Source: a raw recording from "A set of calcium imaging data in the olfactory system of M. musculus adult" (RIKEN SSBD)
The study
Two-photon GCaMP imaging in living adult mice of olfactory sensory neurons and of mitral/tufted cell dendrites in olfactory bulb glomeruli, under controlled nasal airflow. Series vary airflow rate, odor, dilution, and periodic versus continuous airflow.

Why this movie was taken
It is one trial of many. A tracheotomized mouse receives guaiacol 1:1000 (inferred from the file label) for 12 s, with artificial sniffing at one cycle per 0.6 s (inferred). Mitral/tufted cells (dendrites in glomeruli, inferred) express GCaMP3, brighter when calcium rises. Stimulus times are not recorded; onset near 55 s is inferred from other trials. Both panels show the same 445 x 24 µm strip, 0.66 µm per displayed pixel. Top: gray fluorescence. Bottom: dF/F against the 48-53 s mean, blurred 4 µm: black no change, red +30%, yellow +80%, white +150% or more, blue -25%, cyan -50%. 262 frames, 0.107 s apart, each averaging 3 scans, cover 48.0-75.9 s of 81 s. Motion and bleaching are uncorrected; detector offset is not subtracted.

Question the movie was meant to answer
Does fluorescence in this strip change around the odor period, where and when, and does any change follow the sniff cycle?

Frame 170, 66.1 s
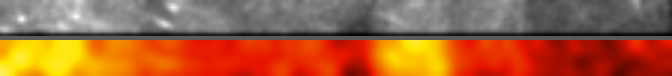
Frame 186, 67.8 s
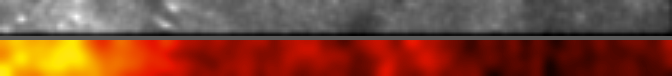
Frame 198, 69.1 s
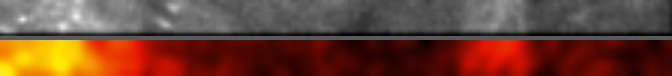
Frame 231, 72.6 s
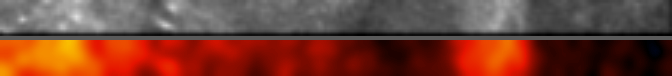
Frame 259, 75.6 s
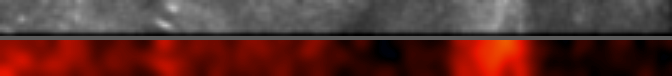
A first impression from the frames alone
One glomerular territory skips a single sniff at odor offset, then returns at nearly its late-odor level. Seen: after the 66.9-67.0 s pulse, the far part shows only a slight shoulder at 67.5 s. It falls to about baseline by 67.9 s, with its core slightly below baseline, then jumps to about +49% at 68.2 s. From 69.3 to 72.4 s it swings between about +31 and +68%, close to its last odor swing of about +37 to +74%. The paired-process territory gives a pulse at 67.5 s, so the airflow itself did not stop. Inference: trace odor in a sensitive glomerulus explains the return but not the skipped cycle. Offset inhibition followed by release or rebound explains both. A valve-switching pulse of clean air followed by residual odor is the main mundane rival. The notes compare the later pulsing with pre-odor airflow drive; the near-match to the late-odor level is a further clue.

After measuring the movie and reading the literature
One glomerulus nearly misses a sniff at odor's end
When the smell is switched off, one small patch of the mouse olfactory bulb answers the next puff of air only about as strongly as before the smell, and one puff later it pulses about twice as strongly for at least seven seconds, while a neighbouring patch goes straight to its own stronger pulses.

What cannot be tested comes first. This is 1 offset event in 1 trial; no other movie was available, and valve, airflow, odor and sensory-axon signals are absent. The cause is therefore open.

The strip contains territories that answer airflow and odor differently. Before odor, the paired-process territory (P) and the far patch (F) give small pulses at the 0.60 s sniff; the bright patch between them (M) gives little. During guaiacol all pulse strongly. After the last odor pulse at 66.9 s, P keeps pulsing, while M and the flank decay without a visible pulse. Airflow continued and odor drive had mostly ended.

F, 1 of the 2 territories with large post-odor pulses, shows only a shoulder on the offset cycle, then a trough of +2.5% at 67.9 s, then peaks of 46, 57 and 65%. Its trough-to-trough pulse is 6.8, against 30.6±2.1 late in odor and 28.9±3.0 after 69 s. The F/P ratio is 0.28, against 0.96-1.43 in 42 other cycles, odor onset excluded. Motion, saturation and repeated frames do not explain it, nor does averaging of 3 scans.

F did not skip the sniff, however. Trough-to-trough height is biased low on a steep decay. Fitting decay plus a pulse gives 0.42-0.46 of F's post-odor pulse, or 0.71-1.11 of its pre-odor pulse; the fit was unbiased on simulated decays. By the same fit P is already at its post-odor level. The claim that survives is that F reaches its doubled post-odor state one cycle later than P. A core below baseline is not confirmed.

The interpretation is open. P's pulses also double after odor, so enhancement alone does not show rebound from inhibition. Trace odor can explain the gap if sensory neurons adapted to strong odor recover after a step-down (inference). Several measurements go against local inhibition: the offset pulse is about pre-odor size, a first-difference estimate puts F above its pre-odor level, and the flank's pulse also returns on the next cycle (-0.1, then 5.5, then 1.6), as a valve transient would predict. M shows no such return. I favour a one-cycle lag in gain, site unresolved, at about 50%.

The record has no paper text, and the probable source, Iwata 2017, was not readable. The nearest paper opened, PMC13066794, describes lasting OFF responses and post-offset suppression in mouse glomeruli; PMC6397952 describes cells sensitive to concentration decrements. What may be new is the one-cycle lag in one patch beside another without it.

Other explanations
1. Offset inhibition then release in the bulb (first reader's reading), about 25% as the site. For: local to F, trough below all neighbours. Against: P's pulses also double after odor without a gap, so enhancement does not show rebound; corrected F pulse is not clearly below pre-odor size. Not excluded.
2. Sensory-neuron adaptation plus trace or retained odor, about 30% as the site. For: neurons adapted to strong odor can respond poorly just after a step-down and then recover on residue, so trace odor can explain gap and return, contrary to the first reader; left patch stays raised for seconds. Against: M, the strongest responder, returns nearly to its pre-odor pulse (5.9 against 4.7). Not excluded.
3. No suppression, only enhancement arriving one cycle late in F, about 25%; overlaps 1 and 2. For: offset pulse is 0.71-1.11 of pre-odor. Against: does not say why P is not late.
4. Valve transient (clean flush, then residue), about 20%. For: valve and odor unrecorded; Q's pulse falls to -0.1, returns to 5.5 on the next cycle, then 1.6, and blocks x 540-600 behave alike. Against: M shows no such return (4.6 against 5.9 later).
5. Motion, focus, saturation, repeated frames, <2%.
Shares overlap and are not meant to sum to 100%.

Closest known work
Nearest opened: PMC13066794 (passages). Same: mouse bulb glomeruli change state at odor offset, with lasting OFF responses and some suppressed after offset; release of odor-evoked inhibition is proposed. Differs: nearly exclusive ON and OFF ensembles; here one patch is driven in odor, weak for one cycle, then driven again. Left as new: the one-cycle delay in a single airflow-responsive patch beside one without delay (1 event).
PMC6397952 (passages). Same: a subset of mitral/tufted cells signals concentration decrements between sniffs; cell adaptation and circuits both offered as causes. Differs: spikes, no isolated airflow pulses.
PMC13116878 (opened). Same: cites airflow-driven glomerular responses. Differs: basal activity.
PMC8059884 (passages). Same: suppressive mitral/tufted calcium signals are matched by glutamate suppression, favouring a presynaptic site. Differs: not odor offset.
PMC3578271 (opened). Same: OFF responses. Differs: juxtaglomerular cells.
PMC8127944 (passages). Same: allows for rebound in the 1 s after odor. Differs: no missed cycle.
PMC3761593 (Patterson 2013, odor afterimage): not available, known by title only.

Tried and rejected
Image shift, saturation, repeated frames: none explain it.
Averaging and excerpting: each frame averages 3 scans over 0.107 s, about 5.6 frames per sniff, so a 0.6 s event is resolved, but peak and trough are blunted. One strip and one excerpt of one trial: these could not create a gap in F and not P, but leave selection of a chance event open. The 48-53 s baseline sets dF/F scale, not the gap. Colour decoding assumed the stated scale; the gray panel agrees.
Stopped airflow: rejected, P pulses.
Full absence of the pulse: rejected by the decay-plus-pulse fit.
Trough-to-trough height alone: found biased by decay in simulation.
Timing shift of F: best-fitting delay 0.00 s.
First-difference drive on the offset cycle is 24 for F and 62 for P (tau 0.25): F is above, not below, its pre-odor level. It depends on the assumed decay and includes surrounding signal, so it was not relied on, but it goes against active suppression.
Subtracting Q from F keeps gap and return.
Searches found no one-cycle gap at odor offset.

